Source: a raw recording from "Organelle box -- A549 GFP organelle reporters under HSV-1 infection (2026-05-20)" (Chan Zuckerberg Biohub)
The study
Live A549 human lung adenocarcinoma cells, each well carrying one GFP-tagged organelle marker, were left uninfected or infected with mCherry-tagged herpes simplex virus 1 at MOI 3 and imaged on a spinning-disk confocal. The collection allows organelles, cell shape and nuclei to be compared with and without infection.

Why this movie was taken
It is one of 9 uninfected control fields for the MAP4 marker; 16 infected fields come from well C2. No virus was added here. Top left: GFP-tagged MAP4 (microtubule marker), maximum projection that may not span the cells' whole depth. Top right: label-free phase, one plane. Bottom left: the viral mCherry channel, one plane, which would fill infected cells. Bottom right: Hoechst (DNA), one plane. There are only 8 frames, at 0, 3, 6, 9, 12, 15, 18 and 21 h after virus was added to the infected wells, so cells can move, divide or detach unseen between frames. Scale 0.349 µm per pixel. Fluorescence is shown at fixed contrast with gamma 0.7; the brightest parts can saturate. Bleaching, drift and focus are not corrected. Fields of one well may overlap and are not independent replicates. The field was not chosen for what it shows.

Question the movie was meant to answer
Without virus, what happens over 21 h to the MAP4 signal, the cells' shape and coverage, their nuclei and the mCherry channel, as a baseline for the infected wells?

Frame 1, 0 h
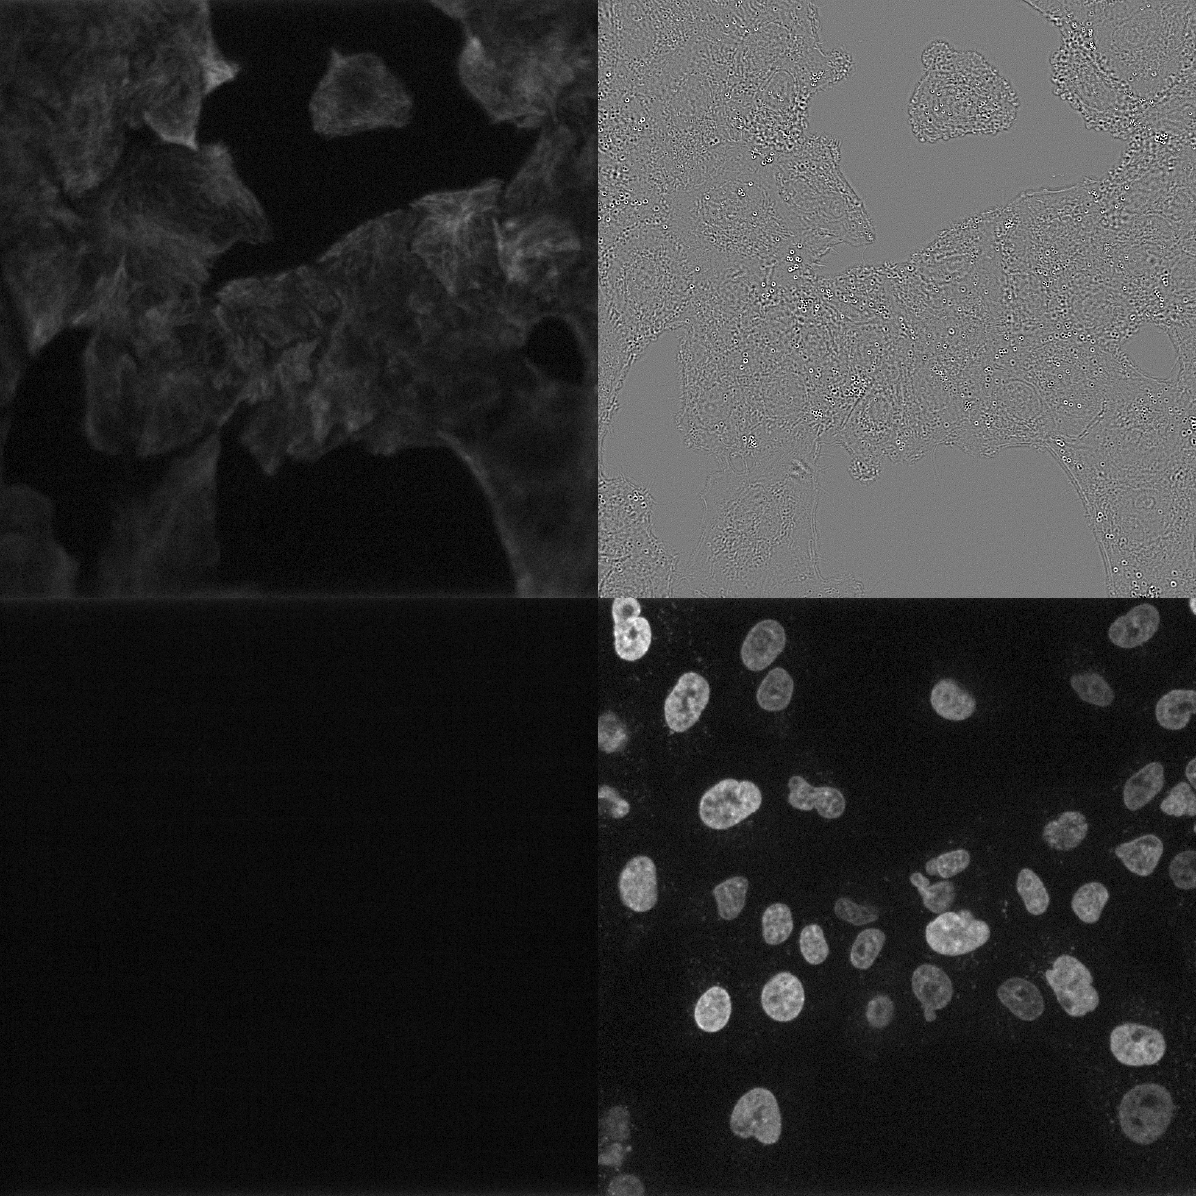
These A549 cells are lung carcinoma epithelium that crawl, adhere in sheets and divide roughly daily. MAP4 binds along the microtubule lattice and stabilises it, so GFP-MAP4 reports the polymer that spaces organelles, carries motor traffic and, in mitosis, is rebuilt into a spindle. In other work, HSV-1 capsids ride dynein along these tracks to the nucleus, and infection later rearranges microtubules, rounds cells and remodels chromatin. Without virus, this field shows how much the same features change through growth and movement alone.

At the start the cells are flat and spread, joined into a sheet interrupted by bare substrate, with one cell alone in a gap, so they have room to migrate and proliferate. MAP4 decorates fine filaments fanning through the cytoplasm toward cell borders; it is stronger in some cells and margins, probably through differing expression, thickness or bundling. The nuclei look interphase, with textured chromatin and dark areas that are probably nucleoli, and no clear mitotic figure is present. Several are large, lobed or carry buds, which shows that irregular nuclei exist here without infection, plausibly reflecting the unstable genome of this cancer line. The viral mCherry channel is dark, as expected with no virus.

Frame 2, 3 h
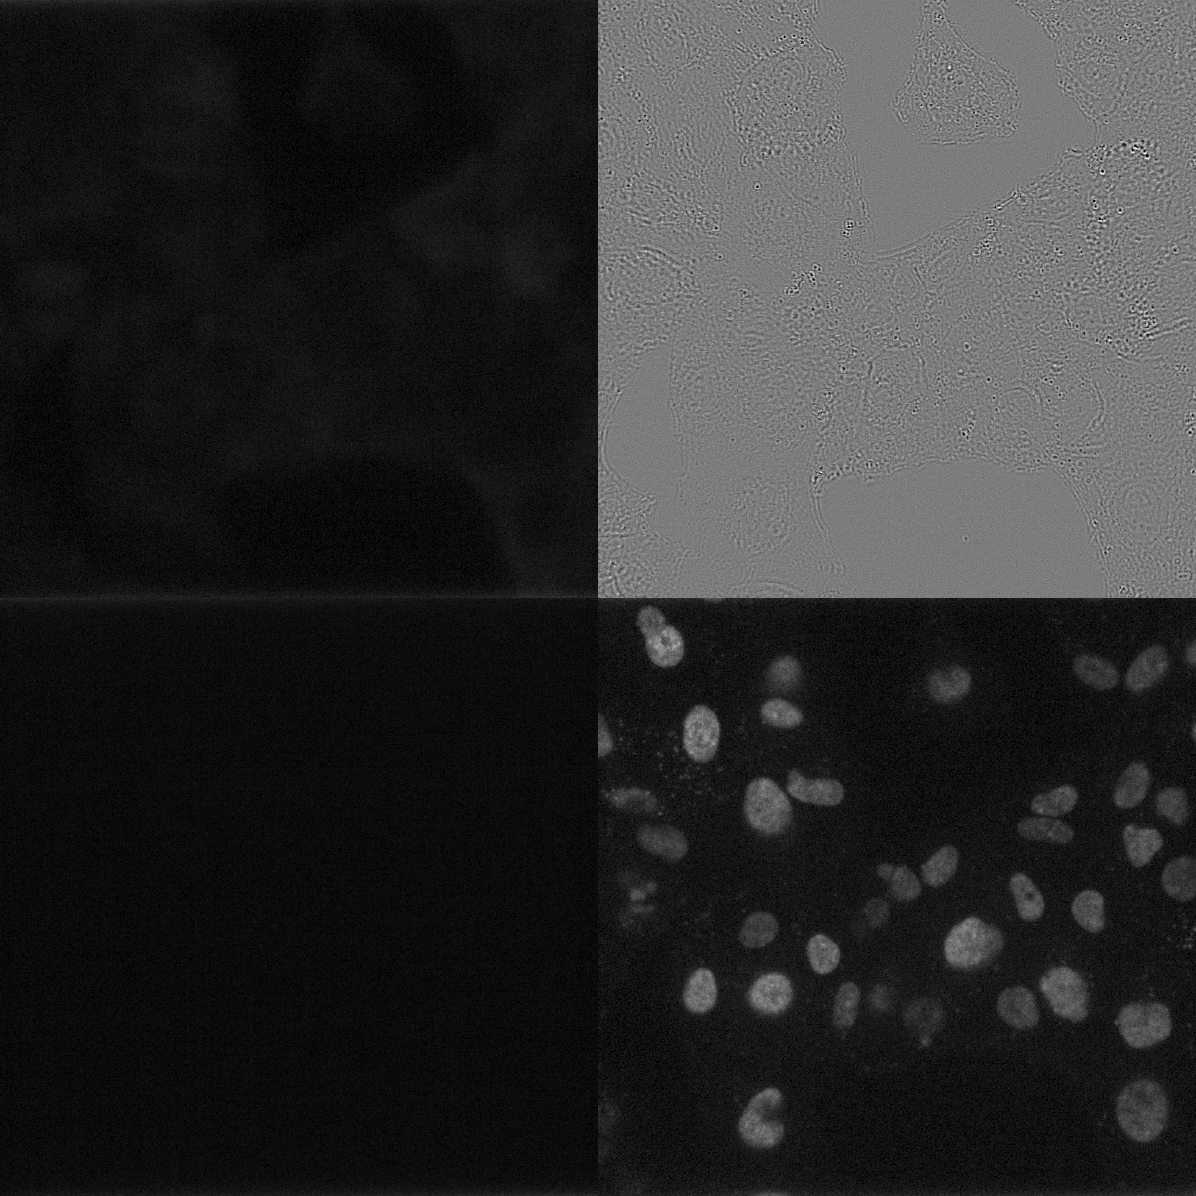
The uninfected sheet keeps spreading: cells advance into free substrate, probably by actin-driven protrusion and migration. In phase, the small hole in the sheet has closed, the cleft along the upper gap has filled, its margin has straightened, and the isolated cell has drawn out a tapered extension. Bare substrate falls from about 24% of the field to roughly 20%.

Division has begun too. The mottled nucleus near the right side of the sheet has probably divided: two smaller, elongated nuclei now lie parallel in its place. It may have been condensing for mitosis at 0 h, though migration could also have paired them. Near the left margin, the large nucleus of 0 h has given way to small, compact DNA bars, two of them facing each other. This is probably a cell in mitosis seen out of focus, perhaps in anaphase, although a dying cell cannot be excluded from this frame.

GFP-MAP4 has fallen to a faint haze without filaments. As nuclei and phase detail have also blurred while cells stay spread, lost focus is likelier than microtubule disassembly; microtubule organisation cannot be judged here, nor can any loss of granules. mCherry stays dark.

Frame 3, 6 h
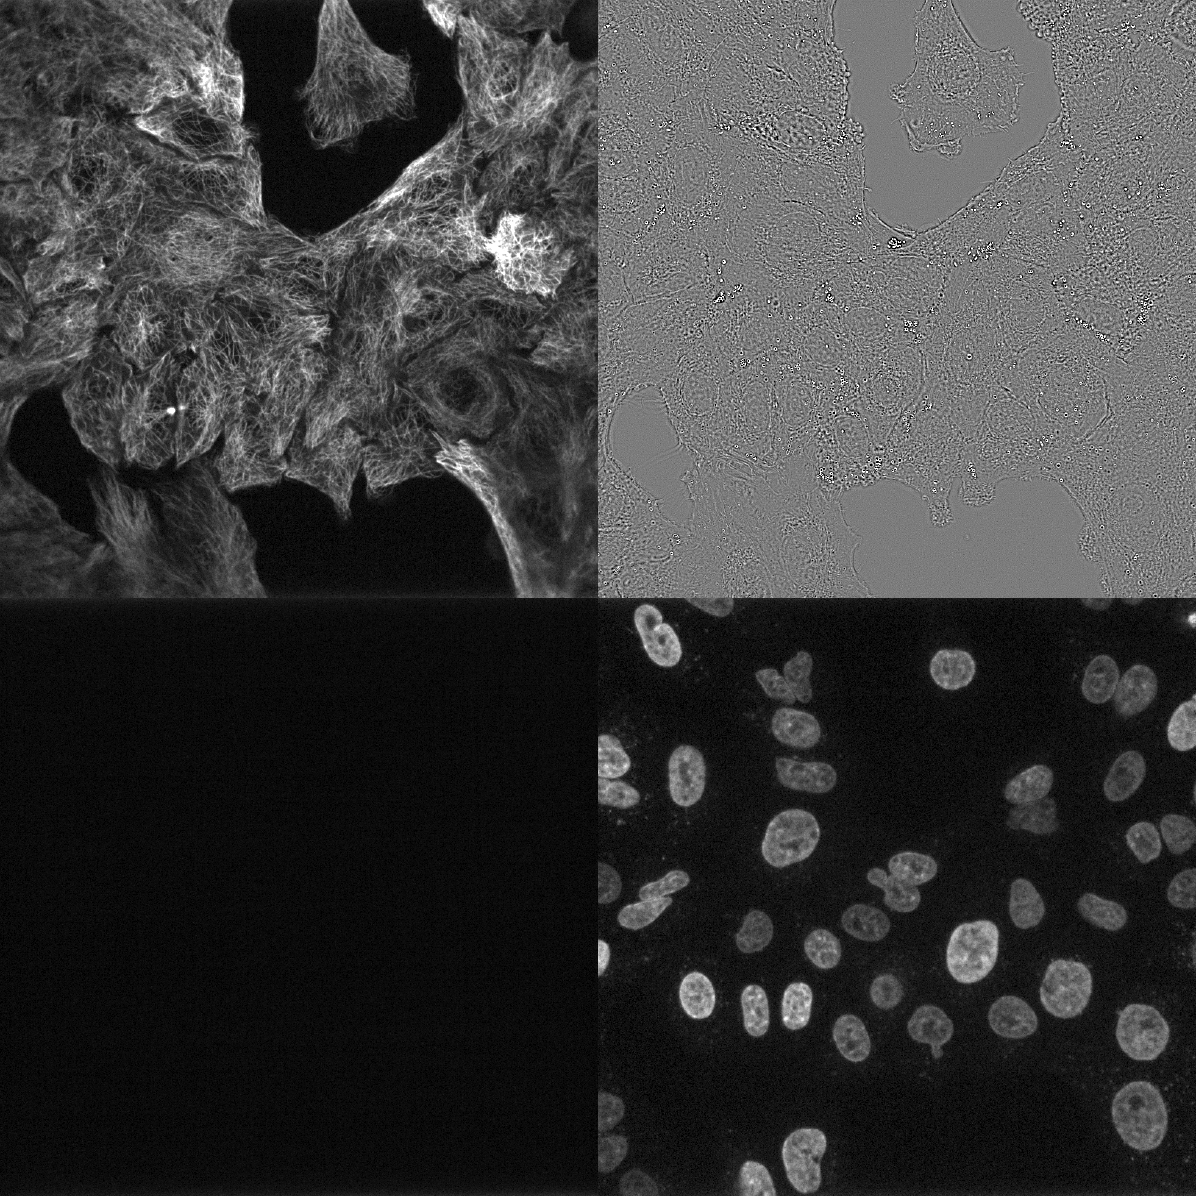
Cell division is continuing in this uninfected sheet. Where one bright nucleus lay in the lower left at 3 h, two similar, elongated nuclei now lie side by side. An intense MAP4 spot and a fainter partner, about 3–4 µm apart, flank the narrow boundary between them. This is probably a midbody, the compacted remnant of the central spindle joining daughters before abscission, and both cells have already rebuilt interphase arrays. The compact DNA at the left margin has become two smooth nuclei, each under its own MAP4 array with a cell boundary between them, so that cell was dividing, not dying. Near the upper gap's left edge, two small irregular nuclei replace one, probably a third division, and a rounded cell with very bright DNA enters at the upper right corner.

The MAP4 network is again dense and filamentous, curving around nuclei and aligning along stretched free edges. Its return with sharper nuclei supports focus loss at 3 h. One cell on the right has coarse, very bright bundles, perhaps from high GFP-MAP4 expression; in other cells, EGFP-MAP4 promotes thick microtubule bundles (PMC10232483).

Cells along the lower gap send out short, microtubule-filled lobes, and the gaps shrink to about an eighth of the field. mCherry stays dark.

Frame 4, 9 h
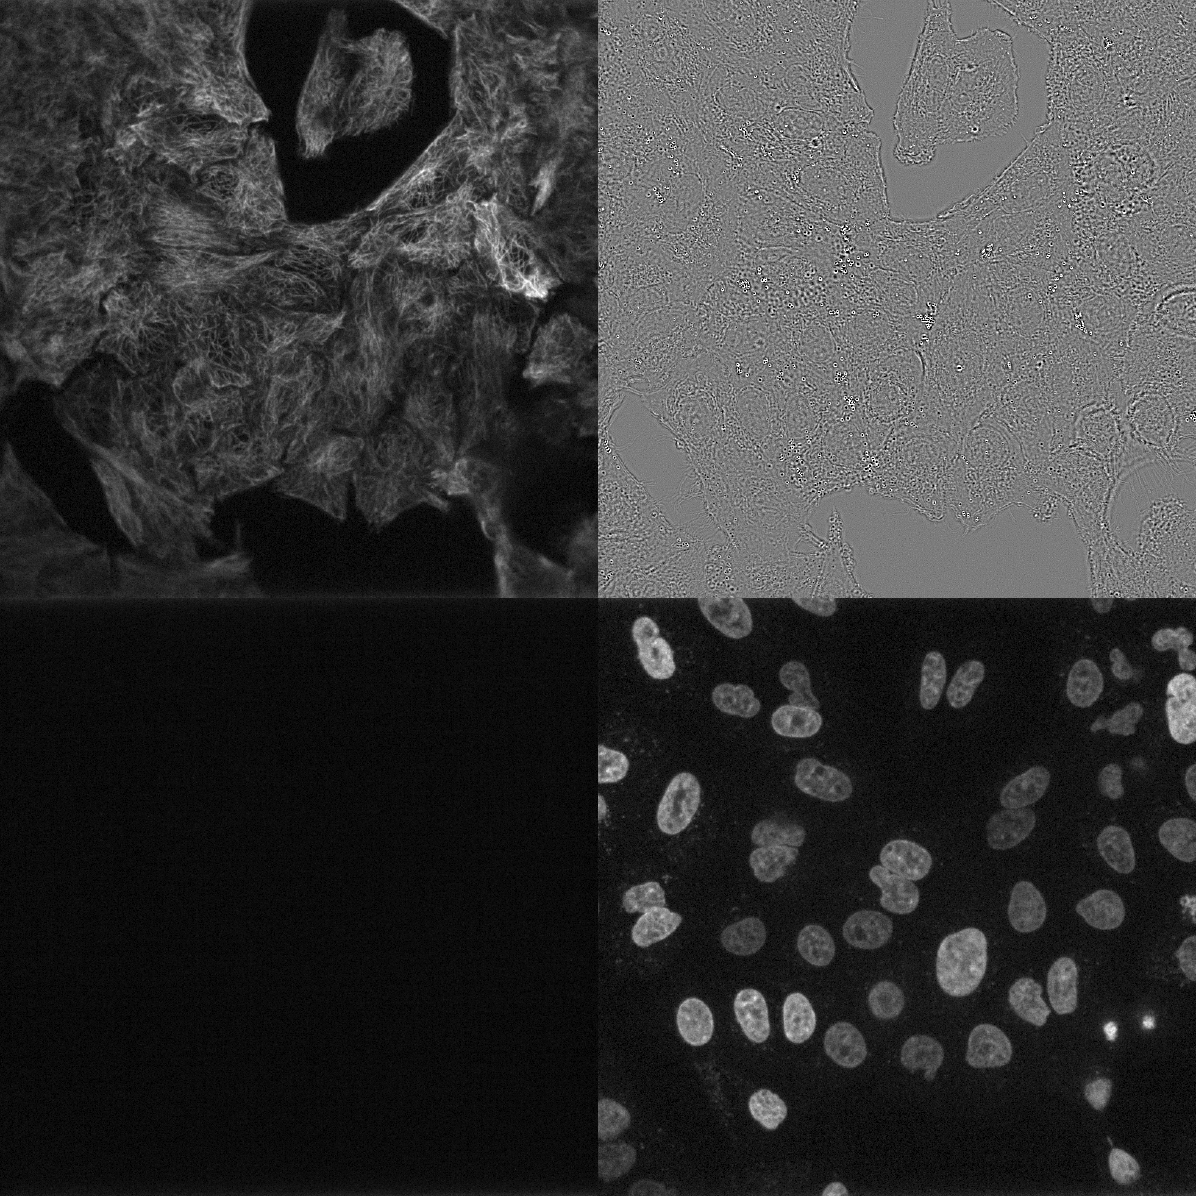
Proliferation continues while the free edges advance. The lone cell in the upper gap has divided: one round nucleus has become two slim parallel ones, beneath two MAP4 arrays separated by a cleft. Left of centre, the large oval nucleus of 6 h has become two nuclei pressed together, probably another unseen division. The earlier lower-left daughters stay side by side with fuller nuclei, and their bright MAP4 spots are gone, consistent with completed abscission and midbody loss.

At the lower right, adhesion is being remodelled. Two neighbouring cells have rounded up, each holding a small, intensely compact DNA mass. They are probably telophase sisters, but pyknotic dying cells cannot be excluded, since no central-spindle MAP4 is resolved. Large nuclei nearby have been replaced by smaller ones, suggesting further divisions, and a rounded gap has opened where cells retracted, leaving fine retraction fibres on the substrate. A further rounded cell with clumped, very bright DNA is cut by the right edge, probably also in mitosis.

Elsewhere, lobes advance into the lower gap and the upper gap's left edge moves inward. MAP4 is dimmer but still filamentous, so bleaching or focus is likelier than depolymerisation; the coarse-bundled cell persists, now elongated. mCherry stays dark.

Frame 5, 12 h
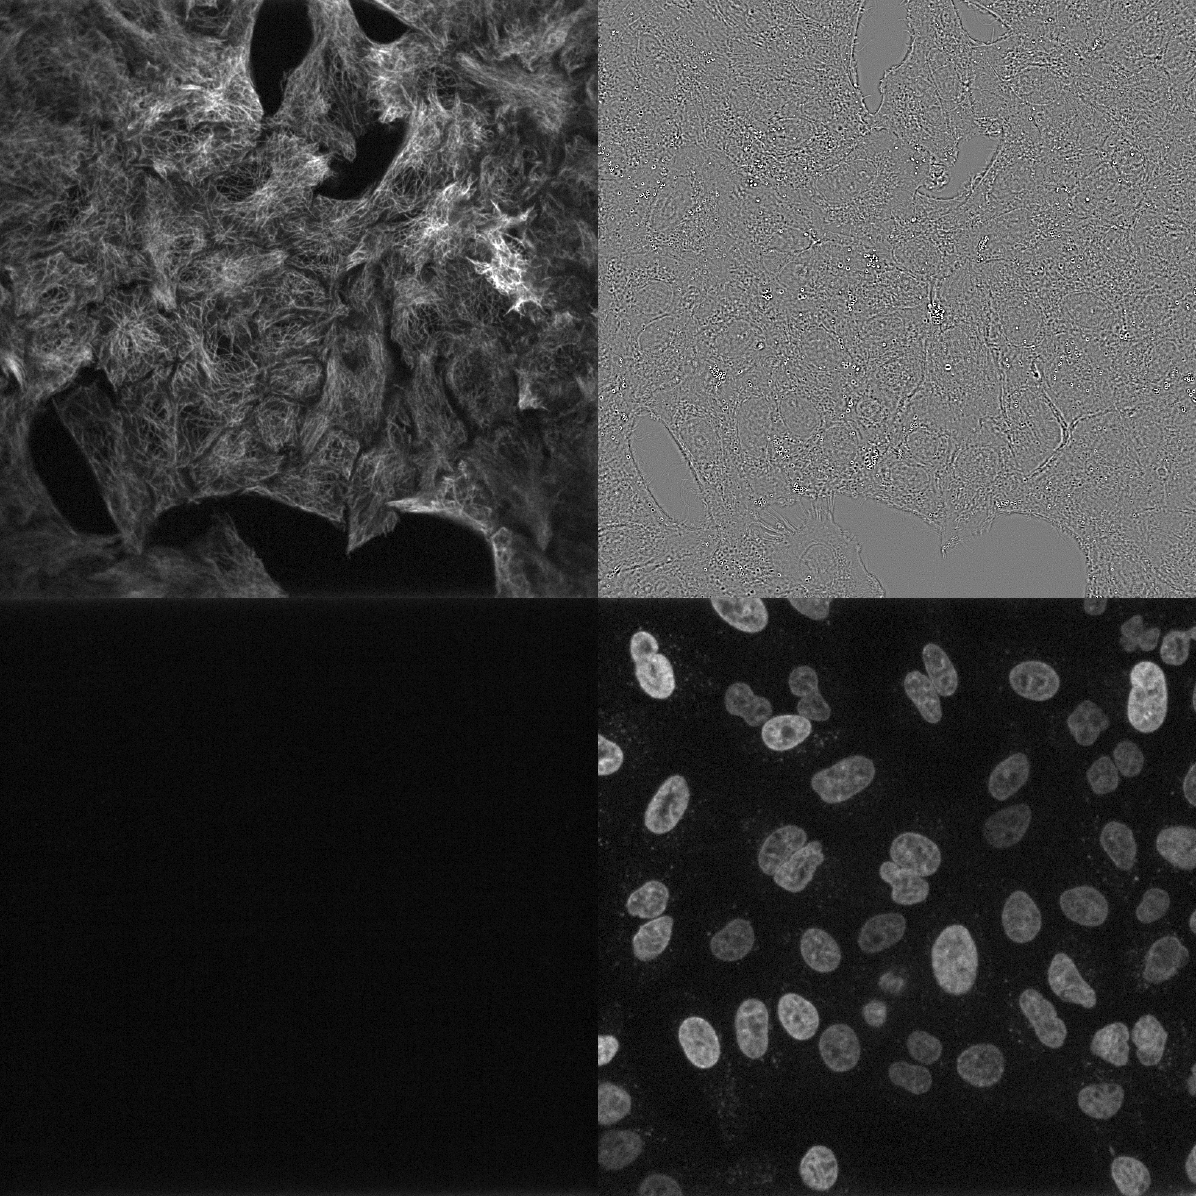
The uninfected sheet is closing its gaps through migration while it keeps dividing. The sister cells in the upper gap have spread until they touch the sheet on both sides, splitting the gap into three smaller openings. Their nuclei remain paired, so bridging, rather than further division, probably explains the fill.

At the lower right, the two compact DNA masses have become adjacent, lobed, textured nuclei in flattened cells, and the rounded gap beside them has filled. This settles the 9 h question: they were telophase sisters, not dying cells. Chromatin decondensation and respreading thus took under 3 h. Two more divisions are likely above the lower gap: one small round nucleus has given way to two tiny, faint ones, and a budded nucleus to two smooth ones.

MAP4 is bright and finely filamentous again, supporting bleaching or focus rather than depolymerisation at 9 h, and focus over bleaching since the signal recovered. The coarse-bundled cell persists, with a ragged outline. mCherry stays dark.

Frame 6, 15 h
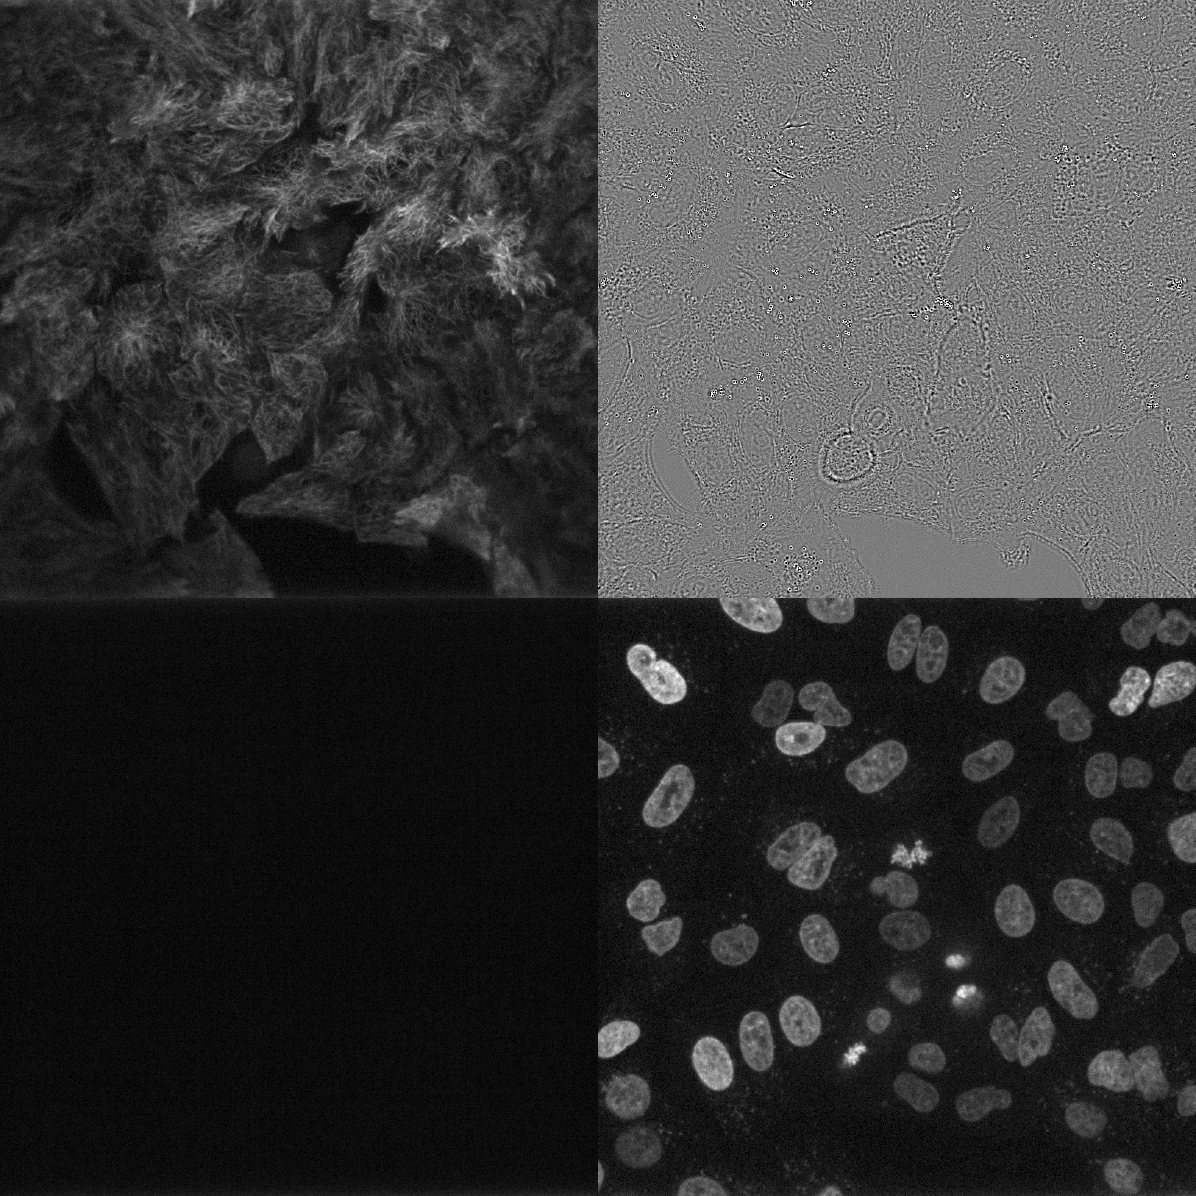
Several cells have entered mitosis almost together, probably by chance in an unsynchronised population. A large oval nucleus at mid-sheet has been replaced by two compact DNA masses inside one long phase outline, consistent with anaphase or telophase. Above the lower gap, a rounded cell holds clumped chromosomes. The partner of a lobed nucleus near the centre has condensed into a ragged cluster, probably prometaphase, though its angular outline leaves early death possible. MAP4 over these last two cells is a filament-free haze, still above bare substrate; the interphase array has probably been dismantled, releasing much of the MAP4 into the cytoplasm. A faint focus between the ragged chromosome clumps may be a spindle pole, but no complete spindle is resolved. Another division was completed unseen: the large, bright nucleus at the upper right has become two bright ones.

Migration has sealed the upper gap, apart from narrow MAP4-poor slits beside the angular mitotic cell and its neighbours, and the lower gaps have narrowed. The two tiny nuclei at 12 h remain small, unlike the re-expanded telophase sisters, which weakens my reading of them as daughters.

The wider MAP4 network is dimmer yet filamentous, as at 9 h, so focus change remains likely. mCherry stays dark.

